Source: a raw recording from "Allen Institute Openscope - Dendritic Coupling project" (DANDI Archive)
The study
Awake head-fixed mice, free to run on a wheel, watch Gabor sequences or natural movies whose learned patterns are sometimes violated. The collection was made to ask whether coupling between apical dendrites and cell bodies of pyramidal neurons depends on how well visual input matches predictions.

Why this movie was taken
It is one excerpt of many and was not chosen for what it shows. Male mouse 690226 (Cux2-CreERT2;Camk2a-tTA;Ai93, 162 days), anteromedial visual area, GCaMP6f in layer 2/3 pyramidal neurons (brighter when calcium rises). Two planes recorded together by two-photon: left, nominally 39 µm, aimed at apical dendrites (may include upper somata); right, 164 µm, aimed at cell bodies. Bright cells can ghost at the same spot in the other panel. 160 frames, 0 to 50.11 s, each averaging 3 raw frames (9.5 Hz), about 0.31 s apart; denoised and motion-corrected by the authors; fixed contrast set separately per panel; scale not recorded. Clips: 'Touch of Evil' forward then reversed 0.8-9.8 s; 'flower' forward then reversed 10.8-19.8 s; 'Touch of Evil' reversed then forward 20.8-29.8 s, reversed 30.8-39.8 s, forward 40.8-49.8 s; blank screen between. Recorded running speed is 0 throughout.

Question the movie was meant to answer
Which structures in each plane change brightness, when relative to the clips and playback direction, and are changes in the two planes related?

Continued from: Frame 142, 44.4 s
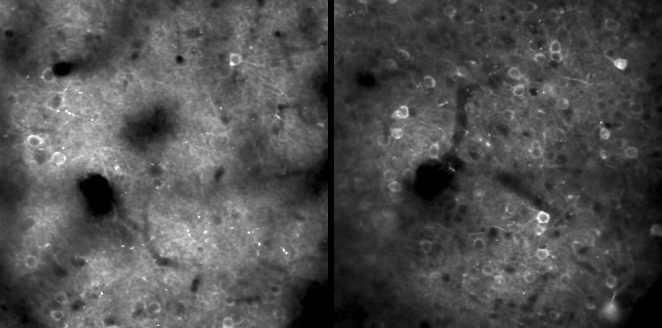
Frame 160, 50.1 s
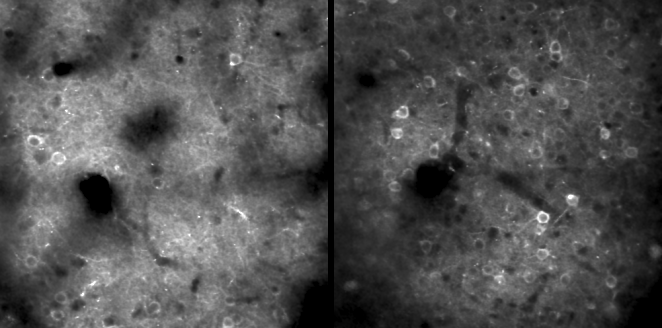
The neuron beside the large vessel probably fires once more. Its blurred soma and several deep branches rise at 44.8 s and peak at 45.1 s; its presumed tuft lights in its usual shape but reaches only about a third of its 2.2 s level, against about half for the deep branches. The branches are faint by 45.4 s, the soma later. Its bursts near 25.8, 35.9 and now 45 s all fall 4–5 s into 'Touch of Evil' despite different playback, but the first clip breaks the pattern, so timing locked to onset remains only a guess.

A long shallow dendrite over that soma's position lights from 45.7 s, after the soma peaks, is brightest at 46.3–46.6 s and fades by 48.8 s. It is neither a ghost nor simple backpropagation from that burst, and may belong to another cell.

Deep cells then fire in succession: the soma left of the large vessel at 47.6 s, and a saturated lower-left soma at 48.2 s with two or three scattered cells within a frame of it. At 49.8 s, in the frame that spans the film's end, a deep soma right of the ring cell fires with its process; a differently oriented shallow branch beside its matching position brightens too, peaking a frame later at 50.1 s, possibly its tuft. No cluster as large as that at 10.1 s recurs. Coupling therefore looks cell-specific and variable, with no direction effect established.

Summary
Layer 2/3 pyramidal neurons fire in sparse, brief bursts. Their calcium probably spreads through branches as spikes invade dendrites, then clears from thin dendrites within about a second and from somata more slowly. Two neurons with long dendrites recur. The one at the lower-right edge lights its soma and deep branches near 0.9, 12.6, 22.4, 25.8, 34.4 and 41.0 s, then its soma again with weak branches at 42.5–42.9 s; separate shallow fragments join every time except 34.4 s. The one beside the large vessel probably fires near 2.2, 8.2, 25.8, 35.9 and 45.1 s. A lower deep soma also fires repeatedly, longest at 25.2–27.4 and 37.8–39.4 s. Most other cells take turns, with near-synchronous groups at 10.1, 25.2–25.8, 35.3 and 37.8 s, so firing is neither fully independent nor population-wide. Shallow dendrites around the large vessel fire near 21.4 and 31.8 s without a convincing deep parent. The ring cell by the oblique vessel stays bright throughout and flashes briefly at 28.4–28.7 s. The mouse does not run, so running cannot explain these events.

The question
The movie answers it partly. Somata, deep branches, upper somata and shallow dendrites all change brightness, during films and blanks. The planes appear related for two neurons: shared rises and falls without copied shapes, while true ghosts are faint patches with the soma's outline. The lower-right neuron's fragments also light with its soma in two other recordings from this mouse, which supports a tuft. No connecting trunk is traced, and 0.31 s sampling cannot show which plane leads. Many deep bursts have no shallow match beyond a ghost. Shallow dendrites began firing about 0.3 and 0.7 s into both clips that opened reversed and not after either forward 'Touch of Evil' start, but they were also fading from an event at 0 s. The lower-right neuron rose across both forward 'Touch of Evil' starts and no other, yet may have begun before them. With so few presentations no clip or direction effect is established.

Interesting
First, the lower-right neuron's presumed tuft answers bursts unequally: its fragments are silent at 34.4 s and strong at 41.0 s, though the deep branches are similarly bright. Backpropagation may depend on spike number or local inhibition; in layer 5 neurons many somatic events fade before the distal tuft [PMC6974354]. The fragments could instead belong to a cell that usually fires with this one. I am confident of the difference, less of the anatomy, and clipping hides burst size. Unclipped traces, a z-stack tracing the trunk and faster imaging would test it.

Second, the shallow branches near 21.4 and 31.8 s fire as a unit without a consistent deep soma. They probably belong to an upper neuron just beyond the field edge: several segments slope back there, and in another recording from this mouse an upper soma at about that place fires with a fan of branches. Dendritic spikes remain possible. Imaging the shifted field with both in view would decide.

Third, scattered neurons sometimes fire within about one frame step, around the end of a clip at 9.8–10.1 s and mid-clip at 37.8 s. They may share input or a spontaneous network state; chance is possible. Comparing the full recording with time-shuffled traces, alongside pupil size as an arousal measure, would test this.

